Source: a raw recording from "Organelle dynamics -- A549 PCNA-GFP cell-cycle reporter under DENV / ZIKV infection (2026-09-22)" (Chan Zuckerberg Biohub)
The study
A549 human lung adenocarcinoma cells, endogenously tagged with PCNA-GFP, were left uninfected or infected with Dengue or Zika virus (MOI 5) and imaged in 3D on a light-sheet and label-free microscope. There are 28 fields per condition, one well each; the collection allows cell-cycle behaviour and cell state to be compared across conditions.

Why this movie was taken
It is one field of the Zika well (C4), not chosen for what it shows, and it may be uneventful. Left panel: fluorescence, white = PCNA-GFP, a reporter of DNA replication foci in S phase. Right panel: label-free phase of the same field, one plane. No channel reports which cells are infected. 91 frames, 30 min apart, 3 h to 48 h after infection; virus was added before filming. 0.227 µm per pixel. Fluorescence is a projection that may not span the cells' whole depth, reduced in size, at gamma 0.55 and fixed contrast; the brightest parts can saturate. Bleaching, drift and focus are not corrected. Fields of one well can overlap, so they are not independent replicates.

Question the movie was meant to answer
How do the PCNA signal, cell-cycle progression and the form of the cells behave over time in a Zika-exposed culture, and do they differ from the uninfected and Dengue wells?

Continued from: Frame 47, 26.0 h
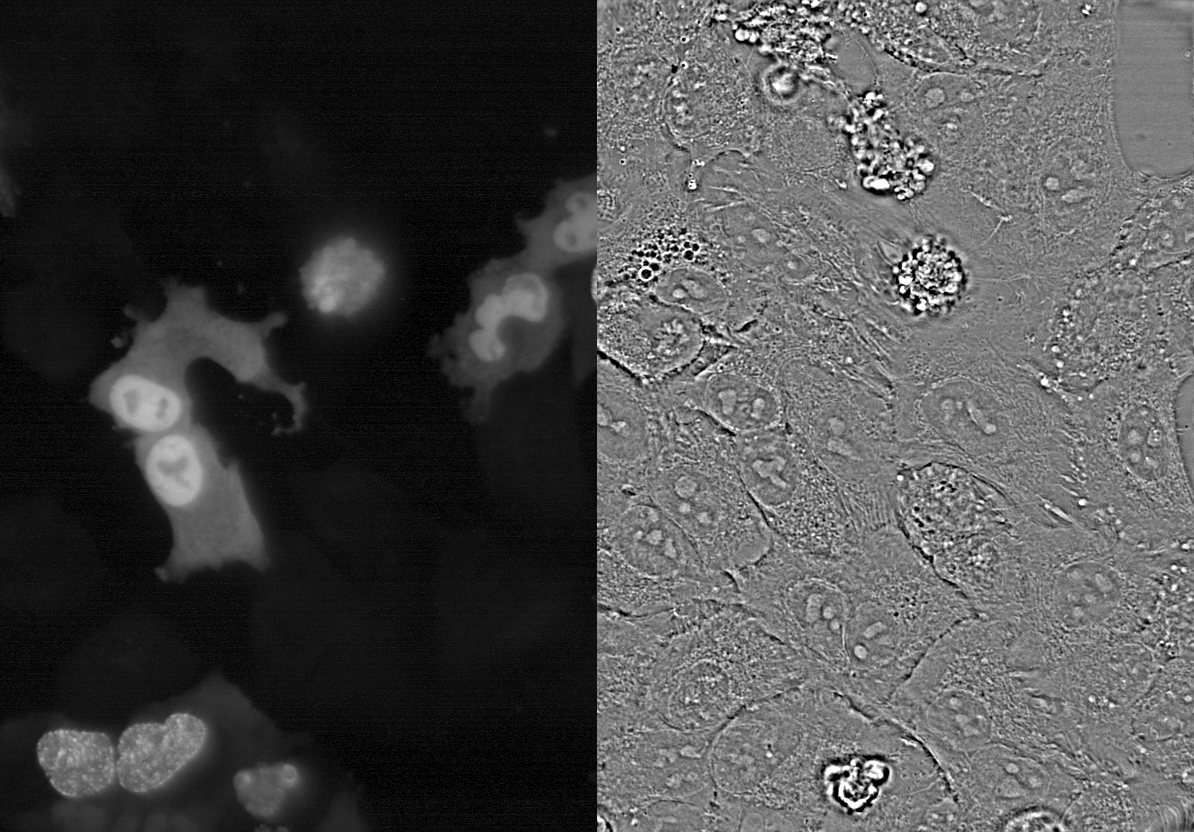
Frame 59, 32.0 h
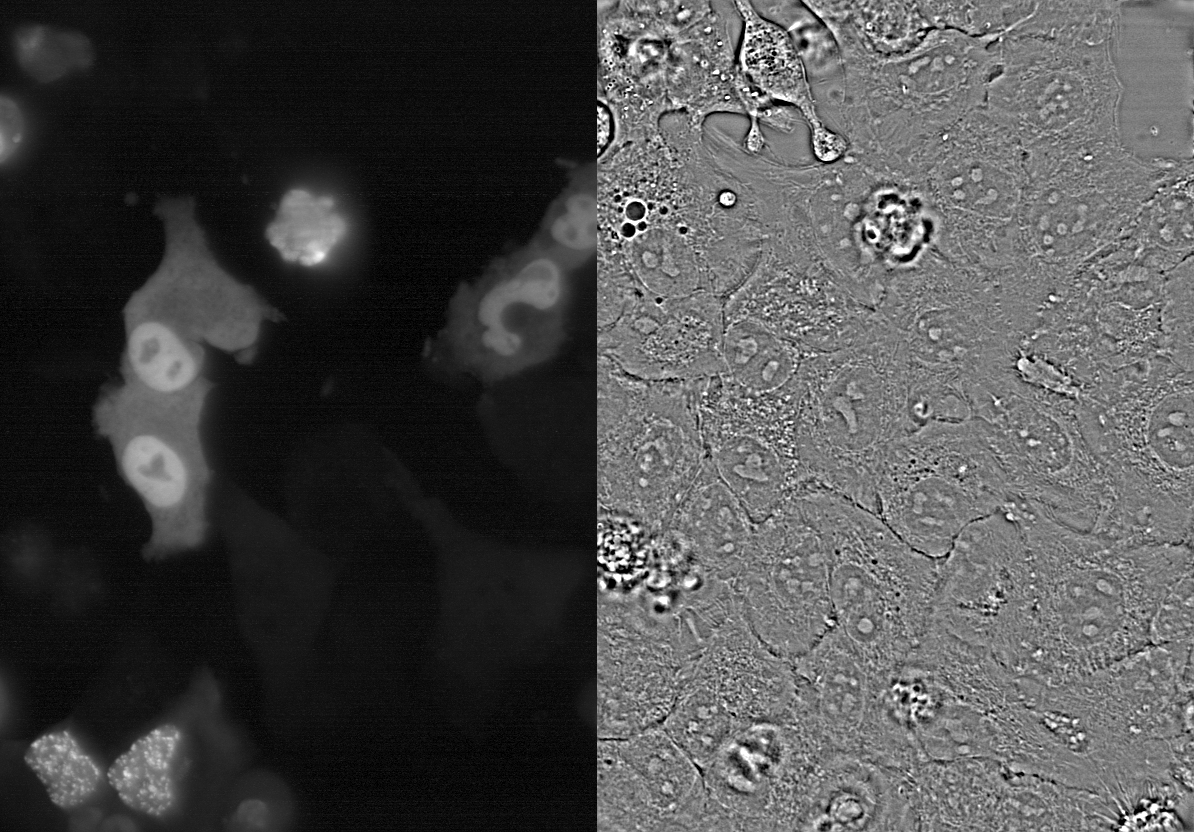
The blebbed paired cell is most likely dying. It has stayed a ball from 26 to 32 h without dividing or re-spreading, whereas the mitotic cells here finished within an hour or so. PCNA-GFP gathers into bright peripheral patches but is retained, so the membrane has probably not yet ruptured.

The lower-left pair is still in S phase: by 32 h both nuclei show bright, coarse foci, suggesting mid-to-late S after about 15–16.5 h. The left nucleus got there unevenly. Its foci faded from 27.0 h to a smooth pool at 30–30.5 h, then returned by 31.5 h, while its neighbour kept its foci. This may be a pause with clamps unloaded, although a rounded body lying against it for part of that time could have blurred its foci. The sisters born at 14.5 h remain smooth, about 17.5 h into presumed G1, nearly twice the lower-left cells' G1, and may be quiescent.

The lobed nucleus now forms a horseshoe. In astrocytoma cells, Zika factories press nuclei into a bean shape by 24 h [PMC8699624], but this one was lobed from birth, so faulty reassembly is the simpler source. Three unlabelled cells draw in at 29.5 h and lie flat again at 30.0 h, probably dividing.

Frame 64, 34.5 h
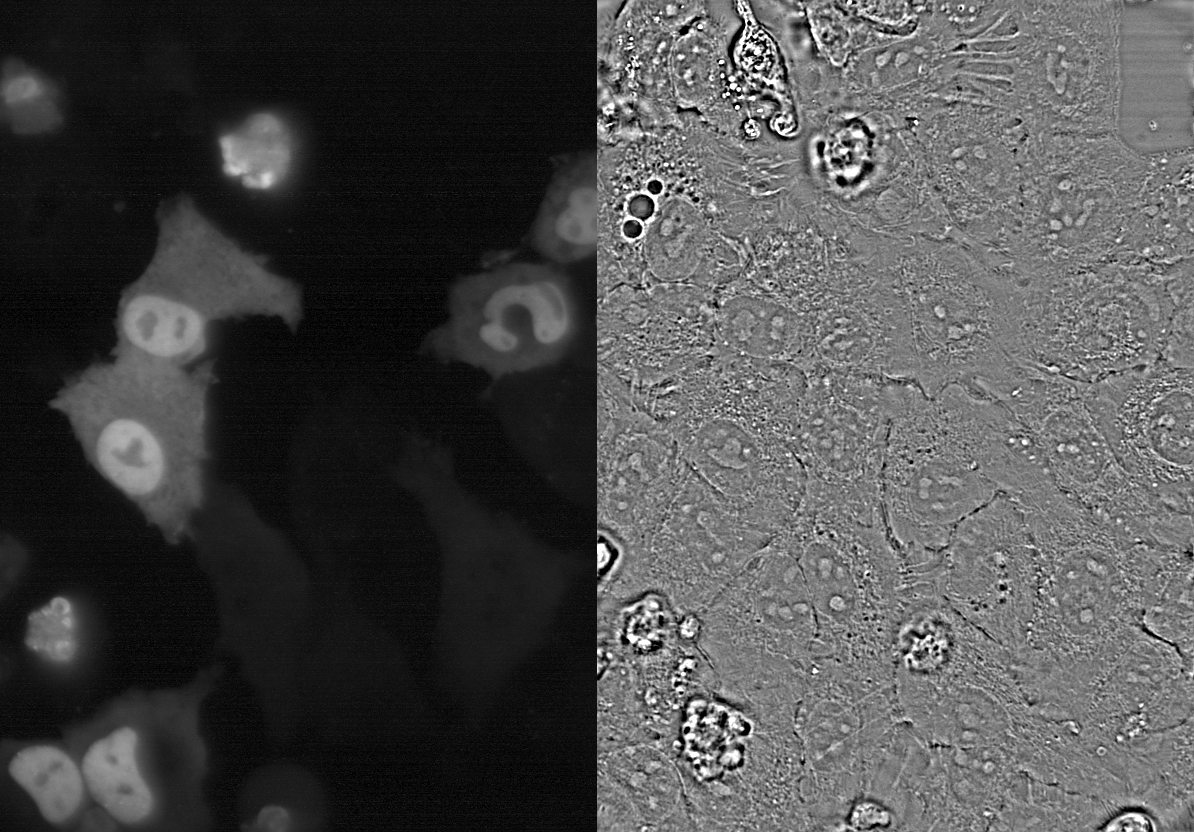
The lower-left pair finishes copying its DNA: PCNA foci become sparser by 33.0 h, shrink to a few bright clusters by 33.5 h and are gone by 34.0 h. As clamps unload, PCNA returns to a smooth nuclear pool with crisp dark nucleoli, so both cells are probably now in G2. S phase lasted about 17–18.5 h, including the left cell's apparent pause, against 13 h in the small neighbour, yet it was completed; replication was slow, not blocked. A cell in an uninfected field replicated for at least 18 h, so this length need not reflect Zika.

An unlabelled cell divides. It draws in its edges on short retraction fibres at 33.5 h with two separating chromosome masses, as in anaphase, and by 34.5 h two nuclei occupy its place. Near the lower-left pair, another unlabelled cell collapses into a blebbed, fragmented ball, consistent with apoptosis. A blebbed PCNA-positive body appears beside it at 32.5 h, possibly drifting in already dying. The blebbed paired cell keeps its PCNA and shifts position, so it may be only loosely attached.

The sisters born at 14.5 h remain smooth after 20 h, and the horseshoe nucleus persists.

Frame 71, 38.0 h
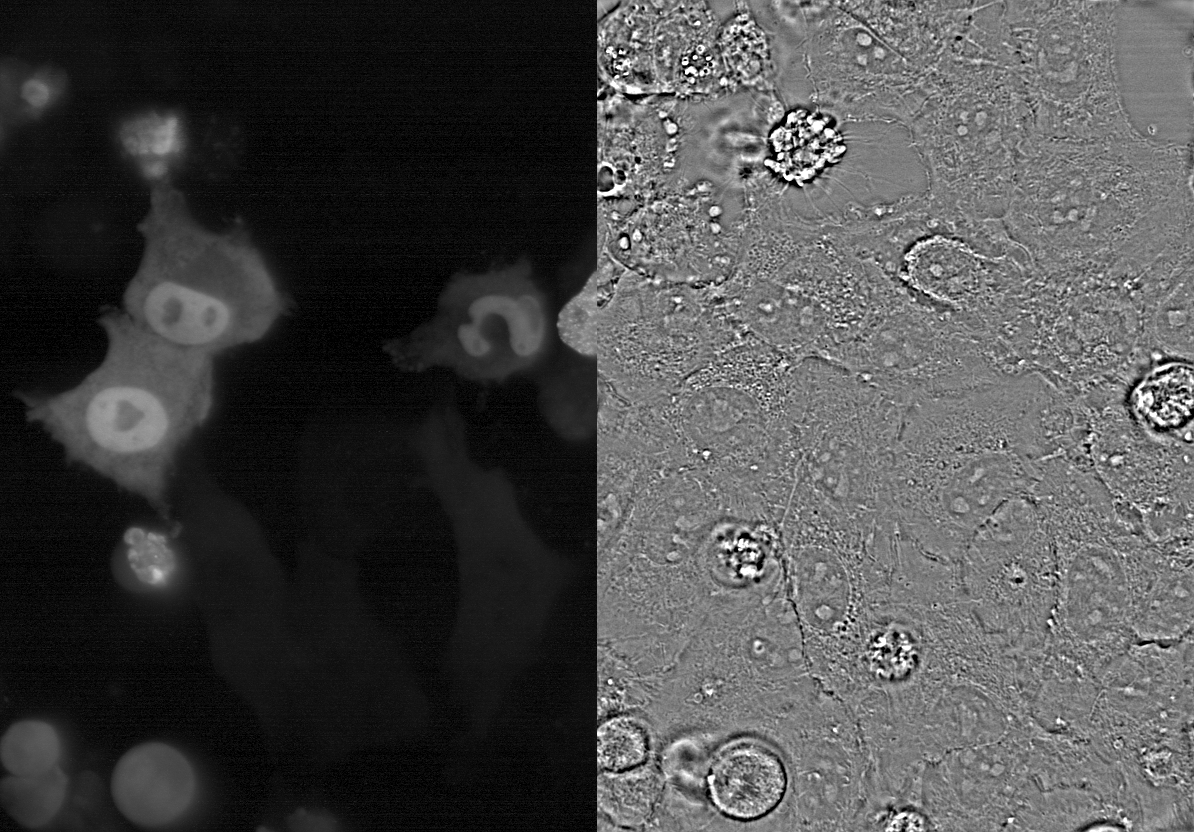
The lower-left pair enters mitosis, confirming that both cells were in G2. The left cell's PCNA disperses by 35.5 h and its neighbour's largely by 36.0 h, as expected at nuclear envelope breakdown; both then round up. G2 lasted only about 1.5–2 h, despite their long S phase. Mitosis itself is slow. The left cell shows a plate-like dark band from 36.0 to 37.0 h and reaches two adjoining spheres, probably daughters, only by 38.0 h, 2–3 h after breakdown began. Its neighbour is still one smooth ball. Earlier mitoses here took about an hour or less, so a spindle-checkpoint delay is likely; stress, light or infection could be behind it.

The vacuole-bearing unlabelled cell rounds up on retraction fibres at 37.5 h, and two vesicle-containing bodies occupy its place by 38.0 h, a probable division. Beside it, another unlabelled cell contracts into a blebbed ball, leaving bare substrate; its fate is unclear. The dying PCNA-positive bodies shift freely, and the blebbed paired cell's signal weakens, through leakage or drifting out of focus.

The sisters born at 14.5 h remain smooth after 23.5 h, strengthening the case for prolonged G1 or quiescence.

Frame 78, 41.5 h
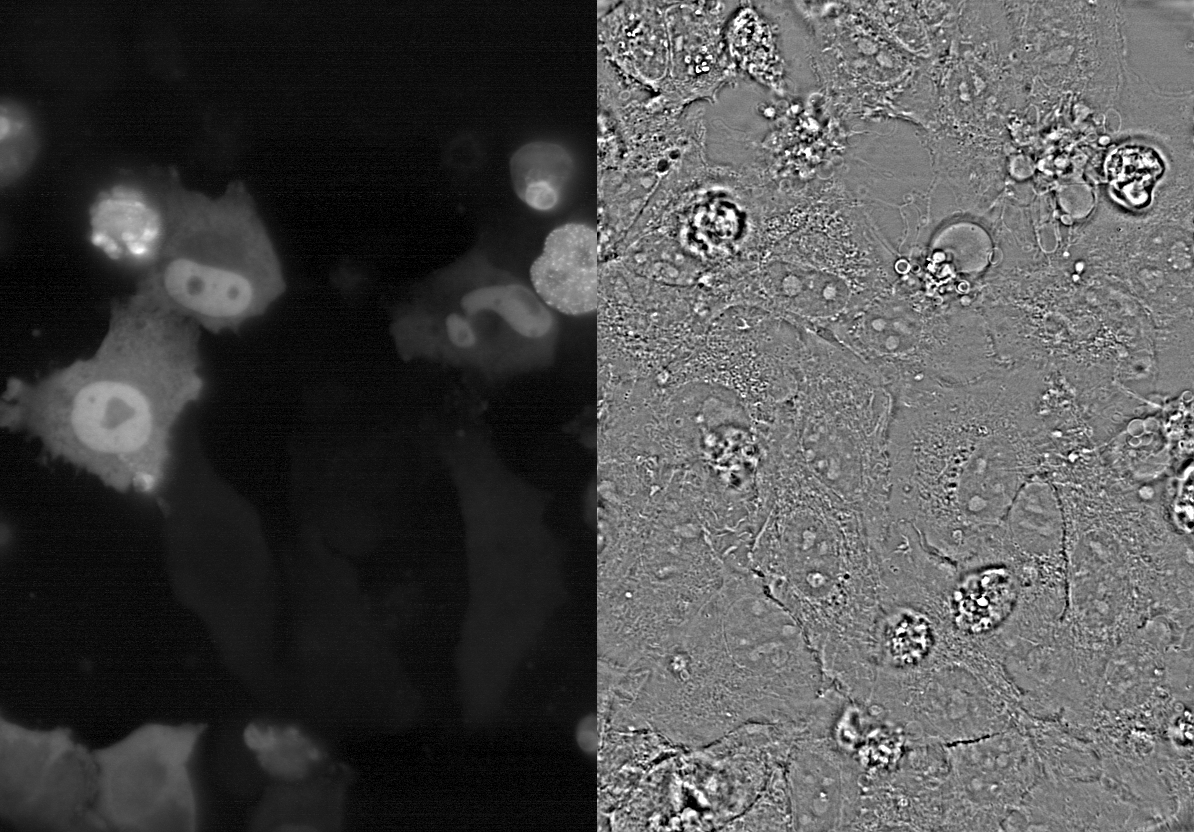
Cell death now outpaces division. Two unlabelled cells at the upper right collapse onto long retraction fibres by 39.0 h, then shed blebs and swell clear blisters by 40.5–41.5 h instead of dividing, which suggests membrane failure after contraction, perhaps secondary necrosis. The cell that balled up at 38.0 h crumbles into granular debris, so it died. Zika cytopathic effect is plausible, but infection remains unmarked.

The lower PCNA-positive corpse fades by 40.5–41.0 h while its granular remains persist against the lower sister, suggesting leakage; engulfment is unproven. The upper one, probably the blebbed paired cell, brightens at 38.5 h, so its earlier dimming was mostly focus, not leakage.

The slow mitotic cell splits in two by 39.0 h, about 3 h after its envelope broke down, and the group re-spreads. Division succeeds, but PCNA does not go home: the nuclear regions stay darker than the surrounding cytoplasm, at roughly 60% of its level, through 41.5 h. Earlier daughters here had PCNA-enriched nuclei within about an hour or a few hours, so a failure of nuclear import or envelope reassembly is likely. The horseshoe nucleus now looks split into two lobes. The 14.5 h sisters stay smooth after 27 h.

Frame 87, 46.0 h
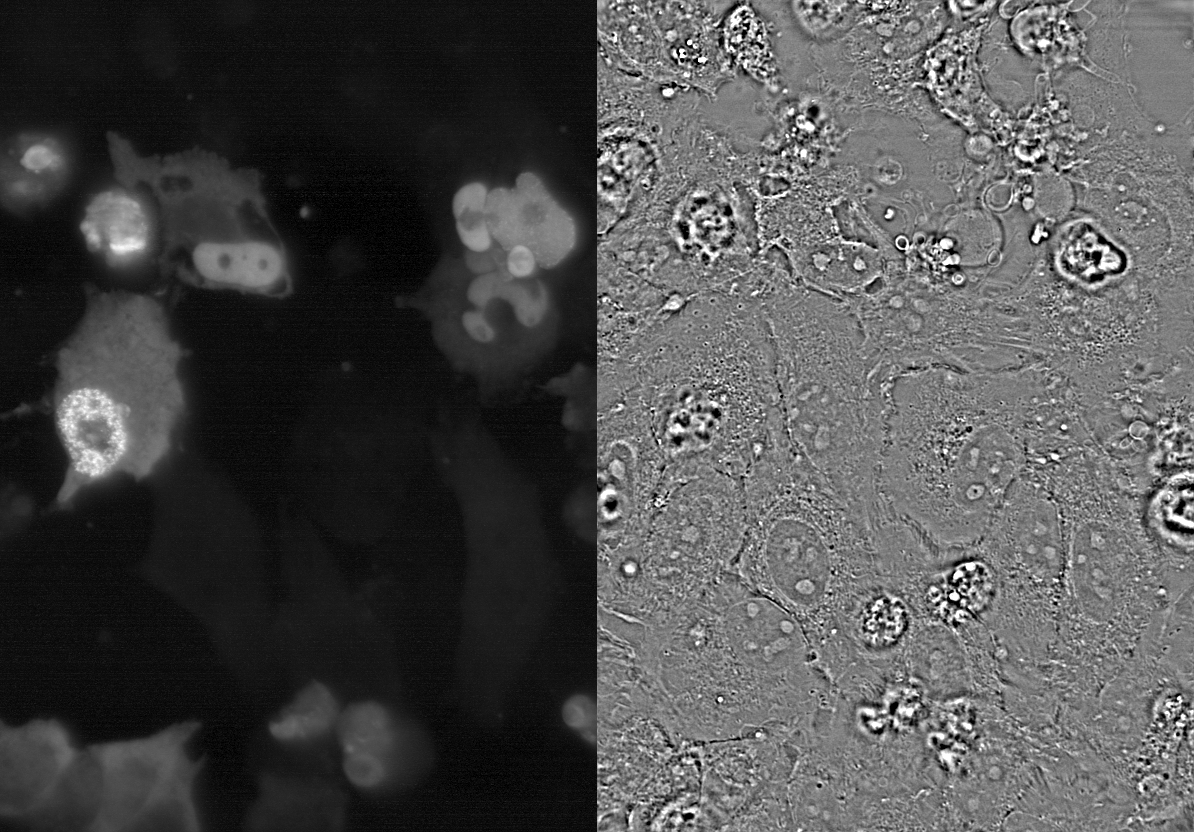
One of the two sisters born at 14.5 h probably starts replicating its DNA after about 30 h. Its PCNA is smooth at 44.5 h, gathers into bright foci by 45.0 h and fills the nucleus around the nucleolus by 46.0 h. That argues against permanent quiescence in this cell. The foci are bright and coarse, but an uninfected cell entering S phase shows the same pattern around its nucleoli; stress-induced repair is a less likely alternative. Its sister stays smooth while gaps open in its cytoplasm, perhaps through vacuolation or retraction.

At the right, a large focus-bearing nucleus loses most of its foci by 45.0–46.0 h, consistent with S-phase completion. It becomes multilobed, with a separate-looking lobe, as rounded PCNA-positive debris lies against it. The horseshoe-shaped neighbour persists; because it was lobed from birth, faulty mitosis is the leading explanation, with viral factories or deformation perhaps adding to it.

The lower-left daughters still hold less PCNA in the nucleus than in the cytoplasm about 7 h after mitosis, favouring an import or envelope defect over slow reimport. More unlabelled cells contract at the upper right, fates unclear.

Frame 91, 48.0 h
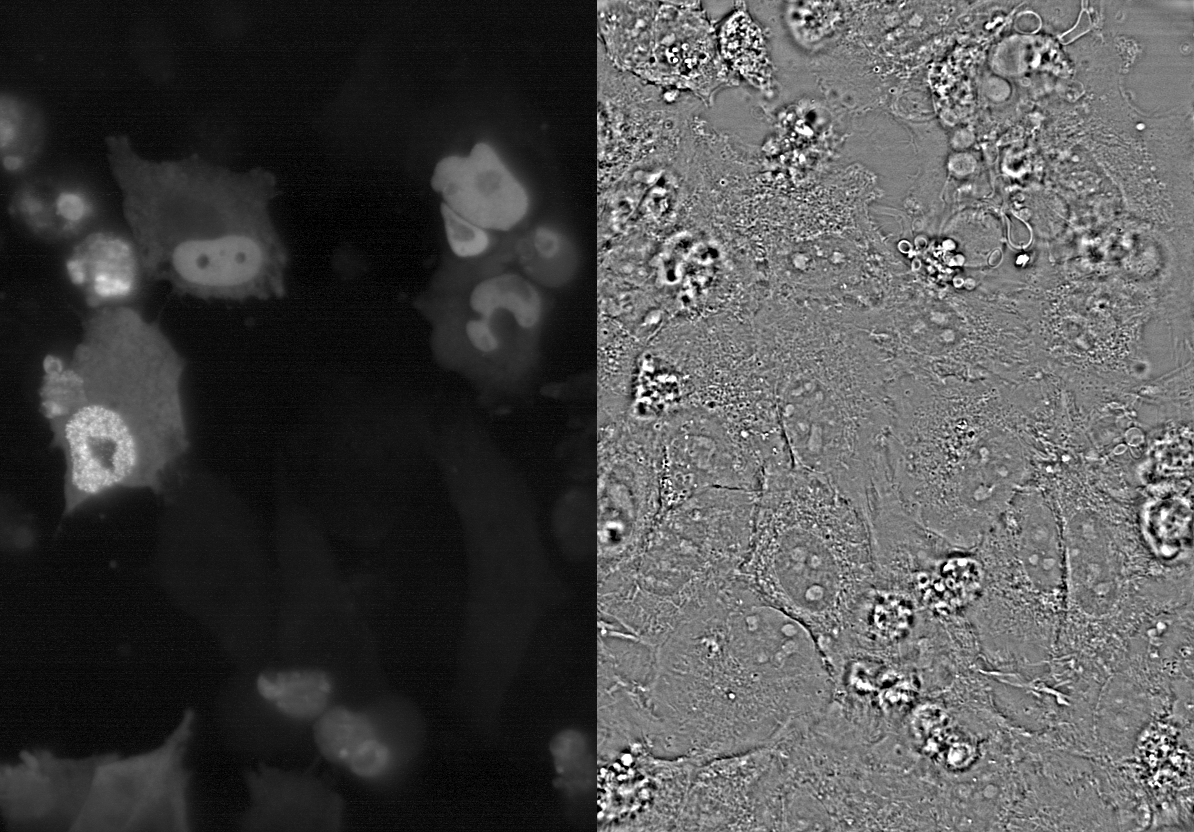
The sister with bright foci is most likely in genuine S phase. Its PCNA pattern becomes denser and finer through 48 h, still surrounding a dark nucleolar region, as expected of many active replication sites. This weakens the stress-repair alternative. A granular body lying over this nucleus at 46.0 h shifts to the cell's edge, and PCNA-positive fragments show there from 47.5 h. The foci remain in the nucleus, so they were not debris signal.

Its smooth sister closes its cytoplasmic gaps by 47.5–48.0 h and extends a ruffled edge, which points to reversible retraction rather than lethal vacuolation. It remains in presumed G1 after about 33 h.

The rounded PCNA-positive body separates from the multilobed nucleus and becomes dimmer and granular by 48.0 h, through breakdown or focus loss. The lobed and horseshoe nuclei persist. The lower-left daughters still exclude PCNA from their nuclei 9–10 h after mitosis, and the leftmost of them blebs from 47.5 h, perhaps beginning to die.

Replication thus continues beside death and abnormal nuclei; attributing either to Zika in a given cell requires knowing whether that cell is infected.

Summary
PCNA reports the cell cycle in these A549 cells: it gathers into foci where DNA is being copied, returns to a smooth nuclear pool when clamps unload, and spreads through the cell at mitosis. From 3 to about 18 h most tracked cells cycled normally. One paired cell left S phase at 10.0 h and divided by 14.5 h; the former spindle-shaped cell left S at 15.0 h and divided by 17.5 h, giving G2s of about 4 and 2 h. The other paired cell left S at 11.5 h but never divided: after about 14 h in presumed G2 it collapsed into a blebbed ball by 26 h. Death then joined division, especially after 38 h. The lower-left pair took about 17–18.5 h to replicate, one cell perhaps pausing, and spent 2–3 h in mitosis; their daughters kept PCNA out of their nuclei. Of two sisters born at 14.5 h, one entered S phase at 45.0 h and the other remained smooth at 48 h. Infection was plausible but never shown.

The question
This movie answers the question partly. PCNA kept cycling through foci, smooth nuclei and mitotic dispersal, so exposure imposed no complete block: S phase ended in the lower-left pair at 34 h and began in one sister at 45 h. Form changed more clearly, from a mostly flat sheet (3.0, 13.5 h) to blebbed bodies (26.0 h) and widespread debris with lobed nuclei (48.0 h). Comparison with a few other fields is suggestive. Near 47.5 h this field and a second Zika field hold a dozen or so rounded or blebbed bodies each, one Dengue field fewer, and three uninfected fields none to two each in intact sheets, so light alone explains the deaths poorly. Long phases are not distinctive: one uninfected cell stayed smooth for at least 27 h, then replicated for at least 18 h. Fields of one well are not independent replicates, only a few cells could be timed, and infected cells are unmarked.

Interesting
1. One daughter of the 17.5 h division had a lobed nucleus by 18.5 h, a horseshoe by 32 h, still bent at 48 h. Zika factories do press nuclei into a bean shape [PMC8699624], but lobing within an hour of birth points first to faulty reassembly; lobed nuclei also occur in an uninfected field. Staining for Zika envelope or NS3, dsRNA and lamin would separate these.

2. The lower-left cells divided by 38–39 h, yet their nuclei held less PCNA than their cytoplasm to 48 h. A pair born near 35 h in another Zika field did the same, whereas uninfected daughters born near 41–42 h regained nuclear PCNA within about an hour. Failed import or envelope reassembly is likely, a link to Zika possible; confidence is moderate, from few cells. A DNA dye, lamin marker, NLS reporter and infection marker would test it.

3. One paired cell divided about 4 h after S phase; the other stayed in presumed G2 for about 14 h and died. A G2 checkpoint arrest from DNA damage or stress is a guess, and infection may differ between the two. Markers of DNA damage, cyclin B1 and infection, followed to the same endpoint, would test it.

